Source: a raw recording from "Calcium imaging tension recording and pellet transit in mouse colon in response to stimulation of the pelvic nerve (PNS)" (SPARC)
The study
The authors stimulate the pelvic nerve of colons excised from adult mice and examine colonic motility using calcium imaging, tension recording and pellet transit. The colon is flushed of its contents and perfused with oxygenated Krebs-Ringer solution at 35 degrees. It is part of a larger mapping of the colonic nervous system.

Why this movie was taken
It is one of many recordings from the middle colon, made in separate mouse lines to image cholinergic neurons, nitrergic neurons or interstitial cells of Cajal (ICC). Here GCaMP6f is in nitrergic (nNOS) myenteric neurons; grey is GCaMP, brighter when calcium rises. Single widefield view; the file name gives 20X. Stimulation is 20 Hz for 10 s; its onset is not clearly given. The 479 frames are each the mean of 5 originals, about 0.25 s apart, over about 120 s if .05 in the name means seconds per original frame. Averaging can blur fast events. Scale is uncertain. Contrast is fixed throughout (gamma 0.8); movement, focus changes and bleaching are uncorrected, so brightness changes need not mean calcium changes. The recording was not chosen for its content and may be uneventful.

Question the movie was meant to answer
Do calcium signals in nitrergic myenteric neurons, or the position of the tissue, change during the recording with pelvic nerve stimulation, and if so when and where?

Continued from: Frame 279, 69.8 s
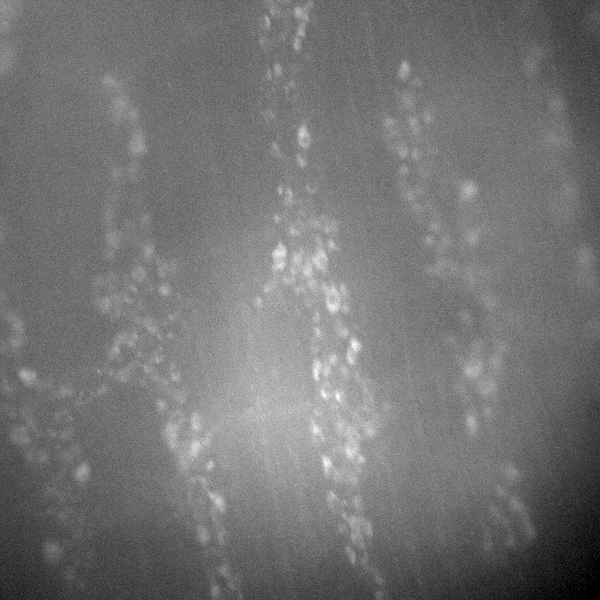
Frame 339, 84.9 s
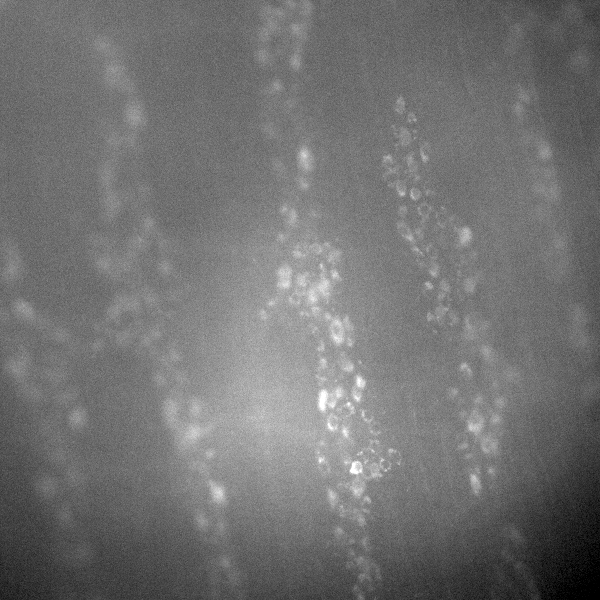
The flank that lagged at 69.8 s now makes the largest return movement, probably because its contraction relaxes late, and then a new slide carries the plexus the other way. By 72.3 s that flank has moved along the ganglion axis nearly twice as far as the central ganglion, and the opposite flank barely moves. All then reverse, the central strip travelling farthest, with most of its movement over by 77.3 s; motion nearly stops at 79.8 s and then creeps back. Focus passes from one flank to the other, so the rings that emerge late on the opposite flank are not recruitment.

Scattered firing is fully back in the central ganglion. A lower soma is bright at 72.3 s, rises more weakly near 75 and 77 s, stays dim from 78 to 84 s and is very bright at 84.9 s among equally sharp, dim neighbours: several calcium rises in one cell. The cell beside the large ring flares at 73.5-75 s, and junction and lower cells near 78 s. A soma on the strip's edge also flares at 84.9 s, and a soma near it was bright at 79.8 s and then faded. With the wall almost still at 80-85 s, synaptic drive or intrinsic firing fits better than rapid stretch.

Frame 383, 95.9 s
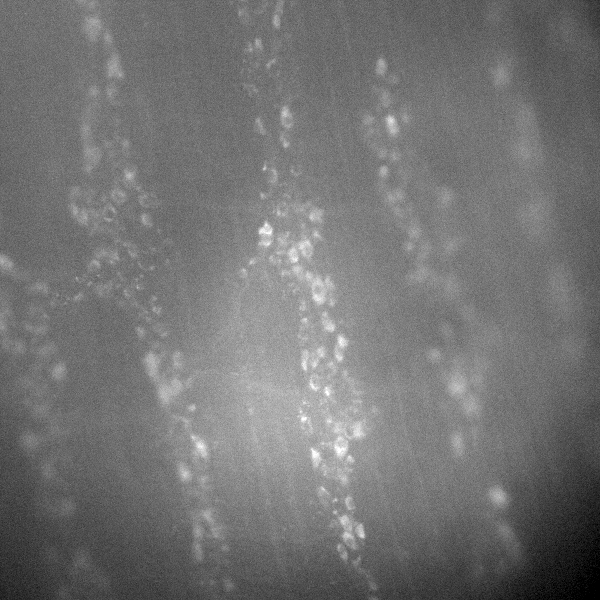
Calcium rises pass between single nitrergic neurons, with some overlapping, as the muscle wall reverses a large axial slide. The lower soma that flared at 84.9 s is dim by 86.6 s although neighbouring rings stay sharp. The opposite-edge cell of the central strip then shines from 86 s to about 90.5 s, and its neighbour takes over from about 90 to 93 s. At 88.4 s the edge cell is joined by the cell beside the large ring, the outer junction pair and a lower soma. The first three were also bright together at 32-33 s, so they may share a drive, but cells this active will sometimes overlap by chance. An inner junction soma flares at 92.3 s. The lower soma fades and brightens again at 94.1 s, as does the edge soma that flared at 84.9 s; a flanking soma also stands out despite defocus.

The plexus slides one way until about 90 s, then returns faster and overshoots. The flank containing that soma leads the return, the central ganglion follows and the opposite flank lags, still moving at 95.9 s after the centre stops. Staggered contraction or relaxation across the ganglia would do this. Nothing here resembles a plexus-wide synchronous response.

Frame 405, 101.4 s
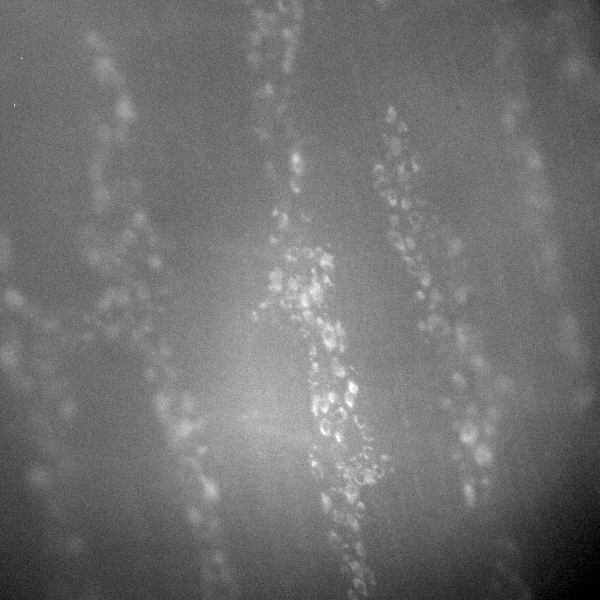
Calcium rises keep passing between single nitrergic neurons while the wall slides more steadily and with much less shear than before. By 96.9 s the bright cell at the outer edge of the junction and a lower outlying soma in a flanking ganglion have faded. An upper soma in the other ganglion on that side also dims and remains unremarkable when that region sharpens at 101.4 s, so defocus does not explain its fall. In the lower central strip, a soma beside the bright ring stands out briefly at 97.7 s. An inner junction soma then rises from 98.7 s, peaks at 99.7 s and fades by 101.4 s among sharp neighbours; an edge soma brightens at 99.7-100.4 s, partly overlapping it.

All ganglia travel similar distances axially, with sideways drift that reverses after about 98.7 s. Tension shared across the wall, perhaps from distant contraction, fits better than uneven local pull. The late rings on one flank reflect tilt into focus, not recruitment; no synchronous pelvic response is evident.

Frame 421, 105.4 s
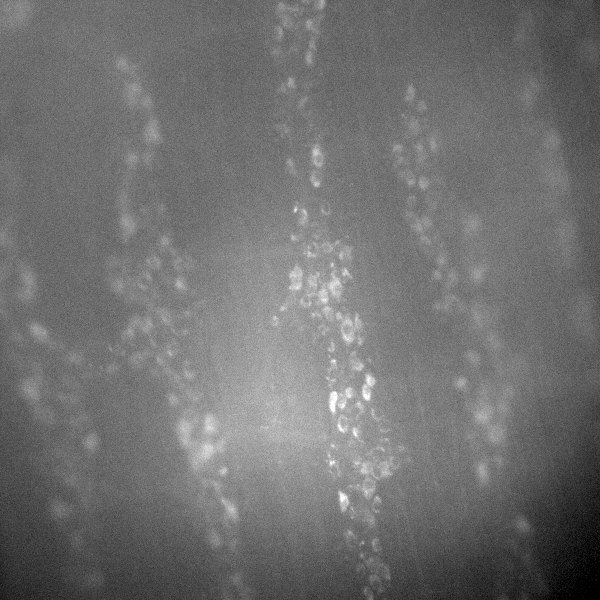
Staggered calcium rises pass through single nitrergic neurons while strong shear returns to the muscle wall. At 103.4 s the cell beside the large ring-shaped soma flares and fades over the next second, although the strip stays sharp. The ganglion-edge cell is bright over the same period and fades more slowly; both are among the most often active cells, so their overlap need not mean shared input. Around 105.4 s, activity has shifted to the opposite-edge cell and a lower soma on that same edge. In one flank, a soma brightens at 103.4-104.2 s and fades, then another stands out at 105.4 s despite spreading blur. On the other flank, a lower soma peaks near 103.4 s.

The whole plexus drifts sideways, but the flanking ganglia slide in opposite axial directions, one mainly before 104.5 s and the other mostly after 104.7 s, while the central strip barely follows. This ends the even sliding at 101.4 s and suggests separately timed contraction or relaxation on each side. No synchronous response across the plexus is evident.

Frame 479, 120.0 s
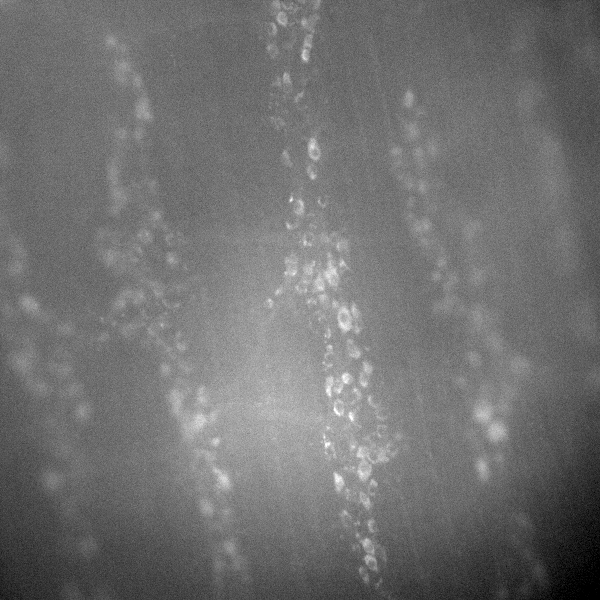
Nitrergic neurons keep firing one by one or in small local groups to the end of the recording, while the muscle wall makes one last large swing. A junction soma flares at about 106 s, stays bright to 113 s and fades by 115.2 s. The cell beside the large ring fires at 108.5-110 s and again at 116 s. The opposite-edge cell fades by about 109 s, is bright again at 110-113 s and then dims, probably a second calcium rise. On one flank, a lower soma peaks at 110.2 s. On the other, one lower soma flares at 117 s and two adjoining cells shine at 120.0 s despite defocus, which fits shared local input.

The wall shears until 112.7 s, one flank lagging, with two quick sideways shifts. All ganglia then reverse axially by similar amounts, fastest before 115.2 s, and partly rebound by 120.0 s, probably contraction followed by relaxation.

Across the recording, scattered firing and axial swings occur both before 30 s and after about 62 s. Between them lie a large two-way sideways excursion and, from about 40 s, a pause in most recurrently active central neurons. If the pelvic train was given at 30 s, as published (PMC11937701), that episode is the likely evoked response: a contraction with selective silencing and local activation, not a plexus-wide synchronous rise.

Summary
Nitrergic myenteric neurons are known mainly as inhibitory motor neurons and descending interneurons, whose nitric oxide restrains colonic muscle. Here a minority fired brief, repeated calcium rises, each in its own time, until about 40 s. Most of those in the central ganglion then fell nearly silent until about 62 s, and scattered firing returned and lasted to 120 s.

The wall swung along the ganglion axis about every 11-12 s for most of the recording, often with shear. The exceptional movement was sideways, along the gut if the ganglia run circumferentially: out one way from 32 to 38 s, back by 50 s, a fast jump the other way at 54-56 s, and return by about 62 s. At 38 s the flanking ganglia lay nearly a fifth farther apart than at rest, so the wall was probably stretched by a distant contraction, though tilt may contribute.

During the pause not every cell was silent: three neighbours glowed at 40.9 s, an edge cell fired at 49-50 and 52-53 s, and a cluster in an adjacent ganglion at 55-59 s.

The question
The movie answers this largely. Tissue position changes throughout, most at 30-62 s. Calcium changes in individual neurons, best supported where sharp neighbours stay steady: 19.3-20.1, 49.2-50.5 and 84.9-86.6 s. The collective change is a pause: fifteen recurrently active central neurons gave 4 rises in 17 s of usable focus (40.5-53.7 and 57.5-61.5 s), where about 29 were expected.

The onset is not in the file, but the published protocol for this kind of preparation gives the train 30 s into a two-minute recording (PMC11937701). Another pelvic-stimulation recording in this dataset, with muscle labelled, shows a similar two-way sideways excursion from about 33 s and raised signal until about 57 s. A pelvic-evoked contraction from about 30 s is therefore the likely explanation, but one recording without a trigger cannot exclude a spontaneous one. No plexus-wide synchronous rise is visible. Defocus leaves the outer ganglia uncertain.

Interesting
1. Silencing of nitrergic neurons: in earlier work about half of them switch off during spontaneous neurogenic contractions (PMC11937701), and the pause here resembles that. It could withdraw inhibition from muscle. Confidence is high for the pause in this ganglion, moderate for its cause. Repeated trials with a recorded trigger, then hexamethonium or tetrodotoxin, would test it.

2. Cells exempt from the pause: the edge cell and the adjacent-ganglion cluster may be neurons that switch on during contraction, or be driven by stretch. Confidence is moderate for timing, low for identity. Imaging the same cells over several contractions, then filling or immunostaining them, would help.

3. Little sign of fixed ensembles: cells that seem to fire together, such as the edge cell, the cell beside the ring and the outer junction pair at 32-33 and 88 s, coincide no more often overall than their own rates predict. Confidence is moderate, because 0.25 s averaging and few events limit the test. Longer recordings at full frame rate with the muscle held still would settle it, bearing in mind that L-type blockers also reduced neuronal responses in this preparation (PMC11937701).

